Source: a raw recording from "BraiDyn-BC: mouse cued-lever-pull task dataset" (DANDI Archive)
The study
25 mice were imaged across the dorsal cortex over 15 sessions while water-restricted and head-fixed, learning to pull a lever with the right forelimb within 1 s of a tone and hold it for water. The collection links cortex-wide activity to movement and learning.

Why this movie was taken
It is a training day 3 excerpt, not chosen for its content. The awake male (VGluT1-Cre::Ai162, 178 days) expresses GCaMP6s in excitatory neurons, viewed through intact skull; signals are population calcium, not single cells. Olfactory bulbs top, visual cortex bottom, left hemisphere left. Left panel: blue-excited fluorescence, fixed contrast. Right panel: blue minus violet dF/F, brighter = more active, against each pixel's 25th percentile in this clip, -5.3% (black) to +32.2% (white); some blood-flow signal remains on vessels. Motion-corrected by the authors. Clip 0-59.4 s, 199 frames, about 0.3 s apart, each averaging 9 raw frames, so faster changes are blurred. No scale. Tones (0.2 s): 3.8, 10.7, 15.7 s (missed), 38.1, 58.2 s (successful pulls); water 38.4, 58.6 s. Many other pulls occur from 6.6 s, the longest 39.4-43.8 s; licks include 10.8-11.9, 38.3-40.3 and 58.5-59.3 s.

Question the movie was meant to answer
How does activity across dorsal cortex relate to tones, lever pulls, licking, reward and body movement early in training?

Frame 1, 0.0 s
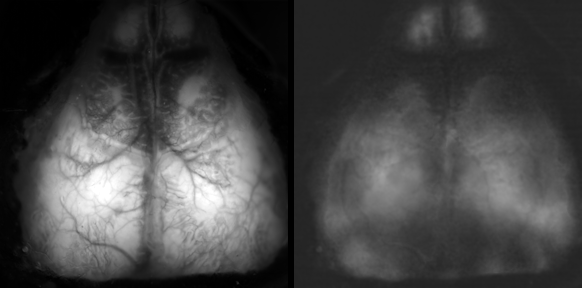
The excitatory neurons of the whole dorsal cortex are being read out together here: when they fire, calcium enters and GCaMP6s brightens, so each patch reports summed population activity, including dendrites and axons, over roughly a second because the indicator decays slowly. From front to back lie the olfactory bulbs, frontal and motor cortex, somatosensory cortex, and visual cortex flanking midline retrosplenial cortex. In other work, motor and somatosensory areas are coupled through direct and thalamic loops, callosal axons help match the hemispheres, and spontaneous movement and arousal drive much of cortex. The experiment asks what tones, right-forelimb pulls (controlled mainly by left motor cortex), licking and water add to that ongoing activity on training day 3.

No tone or logged pull has occurred yet, but the cortex is already active. The dF/F signal is moderately raised in central somatosensory and neighbouring parietal cortex on both sides, extending posterolaterally on the right, and in both olfactory bulbs. Frontal cortex and the medial posterior cortex stay near baseline. This roughly bilateral pattern probably reflects whisking, sniffing or postural movement, though spontaneous activity could also produce it; one frame cannot decide. The uneven raw fluorescence mostly reflects indicator level, illumination and bone clarity.

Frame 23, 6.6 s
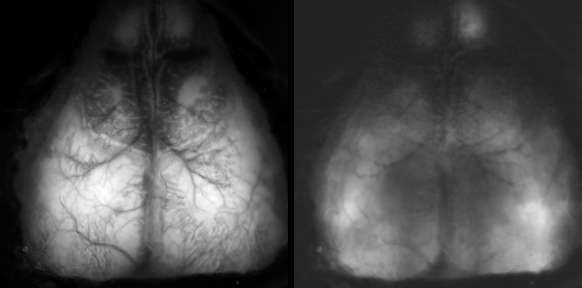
Excitatory populations move through several cortex-wide states here, mostly before the task could have driven them. By 1.2 s the frontal-motor and lateral somatosensory cortex of both hemispheres has become active and overtakes the central parietal territory, which stays as active as at 0.0 s until about 1.5 s and only then declines. Recorded body movement averages 1.7 times the session mean over the first 2 s, so movement with a rise in arousal is the likelier drive. At 3.3 s posterolateral cortex, including visual areas, jumps within one frame to about 29% on the left and 21% on the right; the 3.8 s tone cannot have caused this.

At 4.5 s, after the tone, the dorsal cortex is quieter than at 3.3 s, and it dims further by 5.4 s. No clear tone response stands out, though a brief one could be missed, and auditory cortex lies at the far lateral edge.

From about 5.4 s, after a lick contact at 5.3 s, frontal-motor cortex falls while posterolateral cortex climbs, by 6.6 s more on the right and with the right olfactory bulb, perhaps through sniffing. The posterior rise therefore precedes the first logged pull at 6.6 s. Left motor cortex shows no selective rise, but slow GCaMP6s would barely report a pull just starting.

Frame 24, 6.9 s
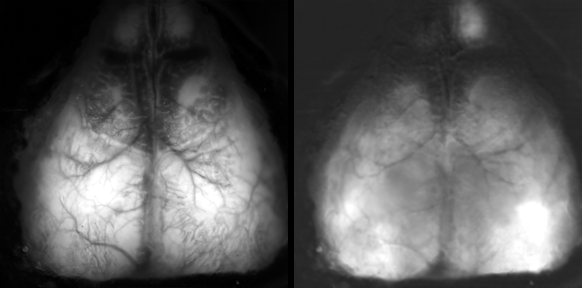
The excitatory network shifts from a mainly posterolateral state to near cortex-wide activation within about 0.3 s of the first logged pull. The right posterolateral focus, in higher visual and neighbouring association cortex, strengthens until its core reaches the top of the dF/F scale, so its true peak is hidden. Visual, central parietal and retrosplenial cortex also rise on both sides, parietal from about 8% to 17%, whereas lateral frontal-motor cortex gains only about 5% and is now the weakest territory.

Left motor cortex joins without standing out from the right, so this looks less like an isolated right-forelimb command than a broad movement or arousal state. Body movement over 6-8 s averages 2.5 times the session mean, the highest of the clip, so trunk and limb feedback probably explains much of the parietal share. Because the posterior rise was already under way before the pull, the pull may be part of this state rather than its cause.

The right olfactory bulb stays active while the left fades, which weakens my sniffing explanation: sniffing would normally engage both bulbs, although airflow can differ between nostrils.

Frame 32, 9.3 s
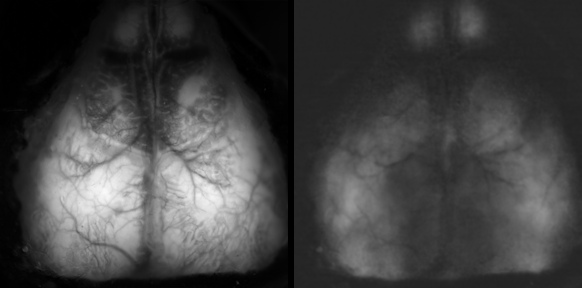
The cortex-wide burst winds down over one to two seconds, leaving a weaker, mainly lateral state. Activity is still high at 7.2 s, when left posterolateral and visual cortex nearly catch up with the right. Cortex-wide signal then falls by about a third by 7.8 s, while right posterolateral cortex still holds three quarters of its peak. This pace fits slow GCaMP6s decay after extra firing ends, or firing that tails off while body movement continues.

Retrosplenial and medial parietal cortex return close to baseline, while lateral somatosensory and posterolateral cortex stay moderately active, perhaps through continuing whisker or body input. At 8.1-8.4 s left lateral somatosensory cortex is about twice as active as the right, with a lick contact logged at 8.3 s but no pull. Mouth or face input is therefore likelier than right-forelimb use; the bias persists, smaller, at 9.3 s, whereas frontal-motor cortex is nearly balanced.

Both olfactory bulbs brighten at 9.3 s, around a lick contact at 9.4 s, as the cortex dims, so they are not simply following cortical state. The left bulb's return makes sniffing plausible again, though breathing is not shown.

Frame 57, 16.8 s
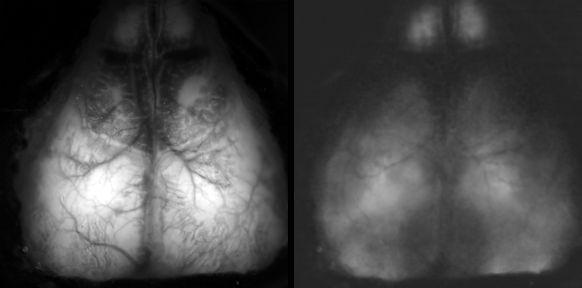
The excitatory network alternates between a lateral-frontal state and near-silence, then enters a parietal-centred state just after the missed 15.7 s tone. At 10.5 s frontal-motor and lateral somatosensory cortex is active on both sides, the frontal part more on the right. Unrewarded licking from 10.8 s, starting with the 10.7 s tone, brings a modest rise in left lateral somatosensory and left posterior cortex by 11.1 s, which fades by 11.7 s. Licking or the tone thus adds a small lateral response but no cortex-wide burst.

Most of the cortex is quiet by 13.2 s. During and just after a second lick bout (13.5-14.0 s) the lateral-frontal pattern returns, reaching about 20% in left lateral cortex at 14.4 s, plausibly with orofacial feedback. It collapses by 15.6 s, with frontal cortex below its reference level.

Central parietal and probably adjoining trunk-hindlimb somatosensory cortex then rise from zero to 10-14% by 16.2 s, within about 0.8 s of the tone and before the late pull at 16.7 s, and peak near 16.8 s with both olfactory bulbs growing. Recorded body movement triples to 1.7 times the session mean over 16-18 s. The tone probably prompted a whole-body movement and a pull too late for water, though the same pattern at 0.0 s had no tone.

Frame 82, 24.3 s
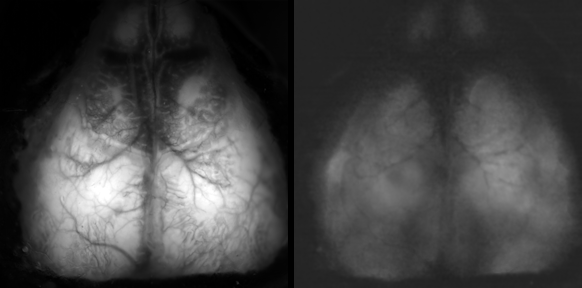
With no tone in this interval, the excitatory network still cycles between quiet and active states, and its active phases accompany self-initiated lever pulls and body movement. By 18.0 s frontal and anterolateral cortex fall below reference while both olfactory bulbs stay strongly active, and by 19.2 s nearly everything is quiet, as recorded body movement drops to 0.2 of the session mean.

A pull and a lick contact at 20.3-20.6 s end the quiet. Frontal-motor, parietal and somatosensory cortex rise at 20.4 s and central parietal cortex peaks near 16% by 21.0-21.3 s, with body movement at 2.1 times its mean. The bulbs follow, and by 21.9 s they and posterior-parietal cortex outlast frontal activity. The bulb-parietal pairing thus follows movement again, which favours trunk and limb feedback with faster breathing over a purely spontaneous state. The sagittal sinus and a posterior vein are brightest at 20.4 s, during the pull, probably a pressure, blood-volume or displacement effect rather than neuronal firing.

Visual cortex dips below reference at 23.1 s. With the next pull and lick at 23.8-24.0 s, frontal-motor, somatosensory and parietal cortex rebound bilaterally by 24.3 s, somewhat more on the right, again without the left-motor bias expected of an isolated right-forelimb command.

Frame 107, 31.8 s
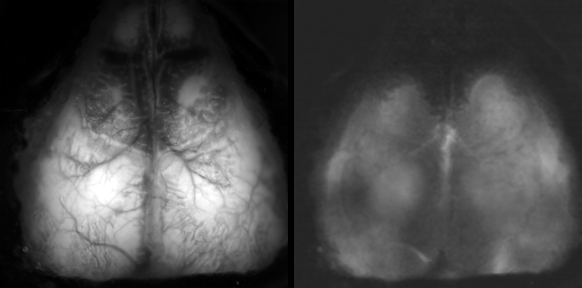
The excitatory network keeps switching states without a tone, and its active phases again fall with lever pulls and body movement. Both bulbs brighten at 24.6-24.9 s, after the pull; by 25.5 s they are fading, frontal-motor cortex is below reference and parietal cortex retains a weak signal. Through three short pulls (25.9, 26.7 and 27.4-27.7 s), activity rebuilds to a bilateral parietal-somatosensory peak by 27.9-28.2 s, with the bulbs active and visual cortex quiet. Body movement averages 2.2 times the session mean over 26-28 s, so trunk and limb feedback is a likely source.

This pattern reverses once movement drops. At 29.4 s frontal-motor and somatosensory cortex are suppressed while visual cortex is slightly raised. By 30.6 s the bulbs and central somatosensory-parietal cortex are both below reference, as frontal and medial cortex rise modestly. Such symmetrical dips probably reflect reduced firing coordinated by callosal or shared thalamic and neuromodulatory input, though a delayed blood-volume change could deepen them.

With the pull at 31.4-31.8 s, frontal-motor, lateral somatosensory and parietal cortex rebound before the bulbs, so the pairing is not obligatory. The sagittal sinus and a posterior vein brighten with this pull, as at 20.4 s, so a small part of the rise is probably vascular or displacement-related.

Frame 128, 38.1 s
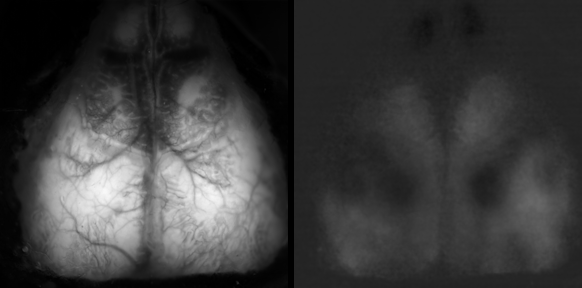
Excitatory populations in somatosensory and parietal cortex run through two bouts of body movement, fall nearly silent, and begin to reactivate around the tone. Central parietal and neighbouring somatosensory cortex reaches about 15% on both sides at 33.0 s, dims at 33.9 s and recovers fully by 35.1 s, while recorded movement stays above twice the session mean. Both olfactory bulbs are strongest around 35-36 s, and at 36.0 s they stay bright while frontal-motor cortex falls below reference, so bulb activity outlasts the cortical bout. By 37.2 s nearly everything is quiet and movement has dropped to 0.4 of its mean.

Frontal-motor cortex rises slightly at 37.8 s, before the tone. At 38.1 s medial frontal-motor, retrosplenial and posterolateral cortex rise, the last more on the right, while the bulbs stay below reference and central parietal cortex stays near it. This frame averages the tone (38.1 s) and the start of the pull (38.3 s). The weak frontal rise can therefore be preparatory, but the posterolateral rise could already be a fast response to the tone or the movement.

The sinus brightens again with the pull at 33.8-34.3 s and fades between pulls, so a brief pressure, blood-volume or displacement effect of pulling is likelier than a slow vascular change.

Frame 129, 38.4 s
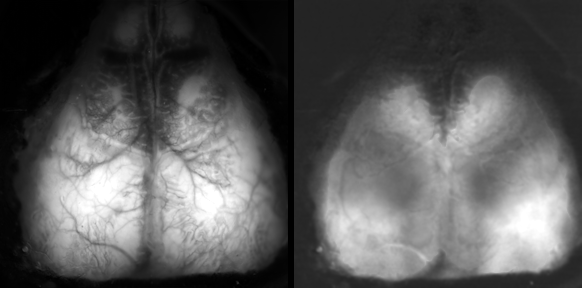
Excitatory populations across nearly the whole dorsal cortex activate together within about 0.3 s as the mouse, just after the tone, pulls and starts licking. The pattern faint at 38.1 s is strongly amplified: right posterolateral cortex reaches the top of the dF/F scale, its left counterpart follows at about 25%, and medial frontal-motor cortex rises past 20% on both sides. Central somatosensory-parietal cortex rises least, and the olfactory bulbs do not join.

The 6.9 s pull without a tone shares the right posterolateral peak, so movement and arousal drive can supply part of this burst. The balance differs, however: frontal-motor cortex was then weak and parietal cortex strong during the clip's greatest body movement, whereas here movement is near its session mean and frontal cortex surges. Tone, licking or a more specific pull-related drive may account for the frontal part. Left motor cortex again does not exceed the right. Water has only just arrived, so reward can hardly explain the rise. Sharp vessel edges suggest slight brain displacement, but not the broad regional increase.

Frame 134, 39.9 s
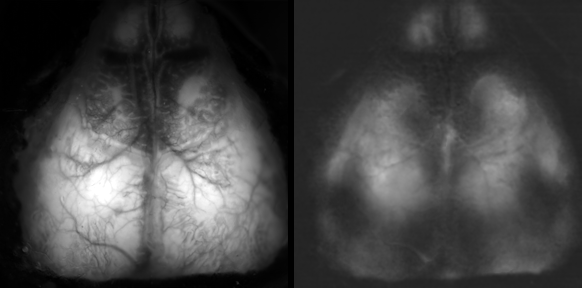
Excitatory activity moves from the cortex-wide burst into a longer-lasting pattern centred on sensorimotor cortex while the mouse licks and, from 39.4 s, holds the lever. Right posterolateral cortex falls from the top of the scale to about 17% by 38.7 s and 10% by 39.0 s, so its drive was brief. The uncorrected fluorescence rises and falls just as steeply, so the violet correction did not create this peak; absorption by returning blood may hasten the fall.

From 38.7-39.0 s, central somatosensory-parietal cortex, weakest during the burst, brightens on both sides and more on the left. Anterolateral somatosensory cortex also stays active, plausibly carrying mouth and tongue feedback from licking. The left bias follows the first short pull (38.3-38.5 s) and suits right-limb feedback, but frontal-motor cortex is brighter on the right. Medial frontal, retrosplenial and posterolateral cortex quiet down, apart from a brief posterior rebound at 39.3 s.

Both olfactory bulbs join from 39.0 s, restoring the bulb-parietal pairing. Since that pairing also occurs without water, sniffing or posture remains as plausible as reward.

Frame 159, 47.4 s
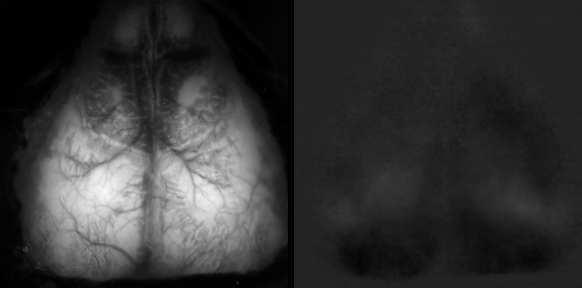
Excitatory populations fall nearly silent while the forelimb still holds the lever, so holding does not require sustained broad cortical activation. By 41.1 s, after the first lick bout ends at 40.3 s, only weak parietal and lateral somatosensory activity remains; by 42.3 s most of the cortex lies below reference, visual cortex most deeply. The 39.9 s pattern therefore probably reflected licking or body movement more than the hold.

With the lever still held, a second lick bout at 42.9-43.7 s brings frontal-motor and lateral somatosensory cortex back from 42.9 s, about 0.9 s before release. This rise is thus likelier to reflect licking or preparation than the release itself. Frontal-motor cortex peaks at 43.8 s, brighter on the right, and central parietal cortex follows at 44.4 s with the bulbs as body movement increases, fitting release or postural feedback. By 45.0 s frontal cortex is quiet while both bulbs and parietal-posterior cortex are active; at 46.2 s bulbs and parietal cortex dip together.

A short pull with a lick at 46.3-46.5 s again lifts frontal-motor and then parietal cortex, fading by 47.4 s. Visual cortex dips below reference at 45.6-46.2 s, briefly recovers and dips again at 47.4 s. These dips follow active phases, so delayed blood-volume increases may add to reduced firing.

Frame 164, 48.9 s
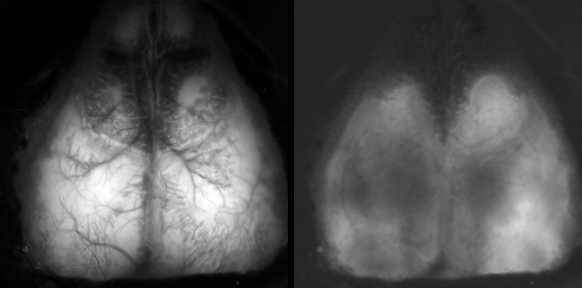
The excitatory network leaps from near-silence to another cortex-wide burst around a self-initiated pull (48.6-48.9 s) and a lick contact at 48.8 s, without a tone or logged water, so neither is needed to trigger this state. Until 48.0 s most of the cortex is quiet and visual cortex sinks to the bottom of the dF/F scale on both sides.

At 48.3 s, just before the logged pull, a focus in right posterolateral cortex rises first, with a faint right medial frontal rise. By 48.6 s frontal-motor, lateral and posterior cortex are active on both sides, but posterior and medial frontal cortex about twice as strongly on the right, while central somatosensory-parietal cortex is spared until it partly fills in at 48.9 s. The olfactory bulbs stay out.

The pattern resembles the 38.4 s burst, suggesting a recurring state around pulling in which arousal or movement recruits connected areas. The right posterolateral lead could reflect preparation, left-sided whisker or visual input, or a local onset that spreads, but 0.3 s sampling cannot separate these. Right frontal-motor cortex again exceeds left, unlike an isolated right-limb command. Visual cortex recovers too abruptly for slow blood-volume change alone, so renewed firing is the likelier cause.

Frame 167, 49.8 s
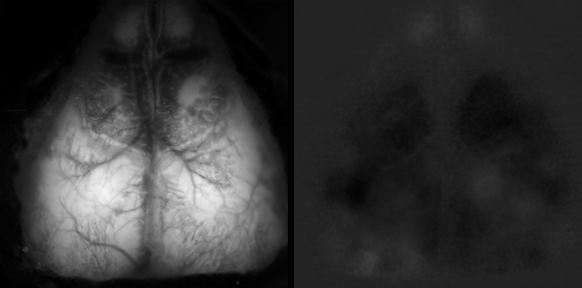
The cortex-wide burst ends almost as abruptly as it began, once the pull is over at 48.9 s, and excitatory populations pass into a quiet state with frontal cortex suppressed. By 49.2 s frontal-motor and right posterolateral cortex have dimmed sharply, while central somatosensory-parietal cortex changes little, so the burst's regional contrast nearly disappears. Weak foci in right lateral somatosensory and posterolateral cortex outlast the rest until 49.5 s, perhaps through continuing whisker or body input.

By 49.8 s frontal-motor cortex is below reference on both sides, more deeply on the right, where the burst was stronger. Reduced firing after the burst or a blood-volume increase could explain this. However, a left lateral somatosensory patch only weakly active in the burst dips just as deeply, so local after-effects of strong firing are not enough.

Both olfactory bulbs faintly return from 49.5 s, again as frontal cortex dims. Right frontal and posterolateral signal halves within 0.3 s, quickly for GCaMP6s, and runs on below reference. A brief, synchronous volley followed by reduced firing and rising blood absorption would fit. The uncorrected fluorescence shows the same peak and fall, so the violet correction did not produce them.

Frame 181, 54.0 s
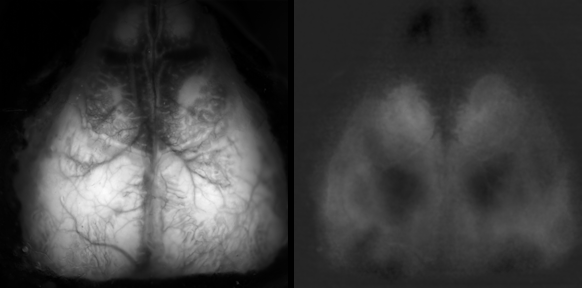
Excitatory populations deepen their post-burst silence, then reorganise into a frontal-lateral state that largely excludes central parietal cortex and the olfactory bulbs. At 50.4 s lateral cortex falls below reference on both sides and right visual cortex reaches the bottom of the scale, while a faint right parietal focus persists. Body movement over 50-52 s is only 0.1 of the session mean, so part of this silence probably belongs to stillness; delayed blood-volume increase could add to reduced firing.

By 51.3 s frontal-motor and lateral somatosensory cortex recover, with paired strips along retrosplenial or medial visual cortex, suggesting callosal or shared thalamic coordination, while the bulbs and central parietal cortex are below reference together. The broader rise at 51.9 s accompanies a pull at 51.7-51.9 s and lights the sinus and veins, as in earlier pulls, then fades by 52.5 s.

After another parietal and visual dip at 52.8-53.7 s, frontal-motor, lateral and posterolateral cortex rise bilaterally at 54.0 s without a tone, in a frame that includes a pull starting at 54.1 s. The bulbs stay below reference and central parietal cortex only returns to it. Left frontal-motor cortex is slightly brighter, which suits right-forelimb use at this pull onset.

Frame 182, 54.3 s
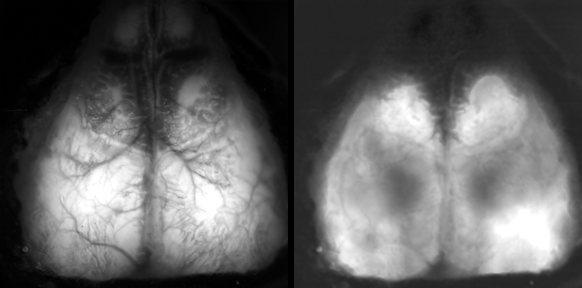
The excitatory network ignites another cortex-wide burst within about 0.3 s, again with no tone or logged water, at a self-initiated pull (54.1-54.3 s). It is the strongest cortex-wide signal of the clip. Frontal-motor and posterior cortex brighten strongly on both sides, and right posterolateral cortex reaches the top of the dF/F scale. The raw fluorescence also brightens there, so the violet correction alone did not create that focus, although displacement could still add to it.

Recorded body movement over 54-56 s is only 0.4 of the session mean, so gross movement does not set the size of this burst; initiation of the pull or arousal is likelier. Central parietal cortex, which was strong in the high-movement bouts at 16.8 and 33.0 s, rises least in both hemispheres and the olfactory bulbs stay out. This selective sparing argues against a uniform optical change and suggests that shared drive reaches some networks while bypassing others.

The 54.0 s pattern was this burst's onset. Frontal-motor cortex was then the brighter region, so the right posterolateral lead at 48.3 s is not a fixed origin. Left frontal-motor cortex slightly exceeds the right, too weak a bias to single out a right-forelimb command.

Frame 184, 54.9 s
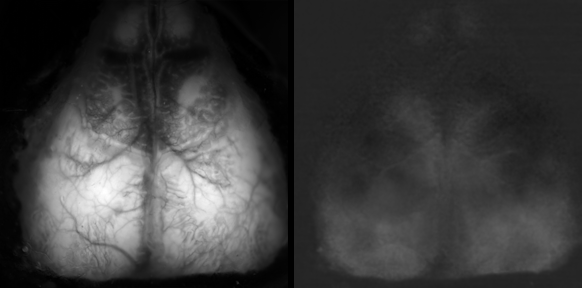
The cortex-wide burst collapses within about 0.6 s, so whatever drove it was brief and did not hold the excitatory network in a sustained active state. By 54.6 s frontal-motor cortex has dimmed steeply on both sides, and right posterolateral cortex, though still the brightest area, is well below its peak. Central parietal cortex falls less because it had risen least.

By 54.9 s weak activity remains in visual and posterolateral cortex of both hemispheres and in a medial frontal-to-retrosplenial strip. Anterolateral frontal and somatosensory cortex drops slightly below reference, more on the right. Medial frontal cortex escapes this dip, unlike at 49.8 s, so frontal suppression after a burst is not uniform.

The olfactory bulbs faintly return as the burst ends, again out of step with frontal cortex. Frontal signal falls to about a tenth of its peak in 0.6 s, fast for GCaMP6s. The raw fluorescence falls equally fast and the brain hardly shifts, so blood-related absorption is likelier than displacement to have contributed alongside reduced firing.

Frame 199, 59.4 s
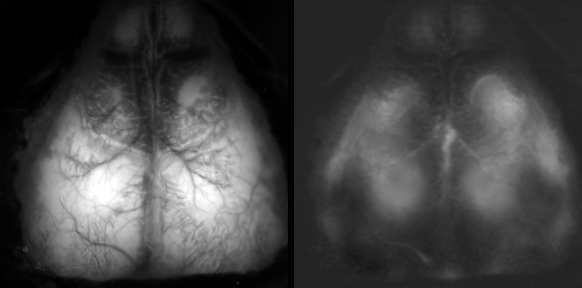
The excitatory network falls silent, rebuilds, and fires another posterior burst with the tone before the pull and water. At 55.8 s nearly the whole cortex is below reference, with visual areas on both sides at the scale floor, probably through reduced firing plus delayed blood-volume increase. A brief bilateral frontal and anterolateral pulse passes at 56.7 s.

From 57.3 s a focus in right visual cortex grows, reaching 11% by 57.9 s while left visual cortex remains below reference and body movement is very low. Medial frontal cortex rises weakly as central parietal cortex and the bulbs dip. This lead precedes the 58.2 s tone and could reflect preparation, visual input or arousal. In the frame starting at 58.2 s, right posterolateral and visual cortex leap to about 24%, left to 15%, and medial frontal cortex to 10-12%. The pull is logged only at 58.5 s and water at 58.6 s, so tone or preparation, rather than reward, probably drives this burst.

The posterior signal fades from 58.5 s. By 59.4 s activity concentrates in frontal-motor, lateral somatosensory and central parietal cortex with weak bulb signal, as at 39.0-39.9 s. This suits licking and mouth feedback with sniffing or posture, though reward cannot be separated. Right frontal cortex again exceeds left; the bright sinus and veins suggest displacement or blood-flow contamination.

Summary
Excitatory neurons across the dorsal cortex fire in coordinated populations, linked by callosal axons, thalamic loops and neuromodulation (known from other work). GCaMP6s reports their summed activity. Here the network switched among a few largely bilateral states. In one, central parietal and somatosensory cortex was active, usually with both olfactory bulbs (0.0, 16.8, 28.2, 35.1 s); its strength followed recorded body movement closely (r about 0.84 over 2 s periods, against 0.3 for frontal-motor cortex). In another, posterolateral and frontal-motor cortex surged within about 0.3 s at a pull, while central parietal cortex rose least and the bulbs stayed out (38.4, 48.6, 54.3 s). The 6.9 s burst was mixed: posterior and parietal cortex surged, frontal cortex little, during the clip's greatest body movement. The later bursts collapsed within about a second, often into below-reference states (42.3, 49.8, 55.8 s). Around both rewards, a broad rise gave way to frontal-motor, lateral somatosensory and central parietal activity with the bulbs, during licking (39.0-39.9, 59.4 s). The sagittal sinus and veins brightened at many pulls, so pulling also adds a non-neuronal signal; in other awake rodent work, body motion drives both neural and blood signals (PMC8802326).

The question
The movie answers partly. Most sharp cortex-wide rises accompanied a logged pull, with or without tone or water (6.9, 20.4, 24.0, 31.5, 46.5, 48.6, 54.3 s). Pull size or gross body movement did not set their strength: the largest burst (54.3 s) came with little movement. At the 58.2 s tone a posterior burst appeared before the logged pull and water, so reward did not cause it; at 38.1-38.4 s tone and pull were too close to separate. The missed tones at 3.8 and 10.7 s evoked little, but after the missed 15.7 s tone parietal cortex rose by 16.2 s, before a late pull. Lever holding did not require broad activation (42.3 s); frontal activity returned with licking before release (42.9 s). Unrewarded licking gave modest, mainly left lateral rises (11.1, 14.4 s). No left-motor bias marked right-forelimb pulls: the right frontal rise was the larger at 11 of 17 pull onsets. Two successes in one session leave tone, reward and learning effects unresolved.

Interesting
1. The bulbs and central parietal cortex often rose together, and both followed body movement (bulbs r 0.6-0.7). Trunk and limb feedback with faster breathing would explain this; bulb activity follows breathing in rats (PMC4053074). I am fairly sure of the link to movement, less of its cause, and the pairing is not obligatory (31.8 s). Record nasal airflow and body video, and block nasal input.

2. Right posterolateral or visual cortex led before the pull at 48.3 s and before the tone at 57.3-57.9 s, and dominated several bursts. This could reflect preparation, left-sided whisker or visual input, or lateralised arousal. Some GCaMP6 lines show abnormal large, brief events (PMC5604087), but those favour anterolateral cortex. I am confident of the asymmetry. Track pupils and whiskers, map sensory areas, and add electrode recordings.

3. Visual cortex sank to the scale floor on both sides before (48.0 s) and after (55.8 s) bursts. Low arousal, active inhibition or delayed blood volume could explain this; I have low confidence in which. Combine electrode recordings with independent haemodynamic imaging, then silence local inhibitory neurons.

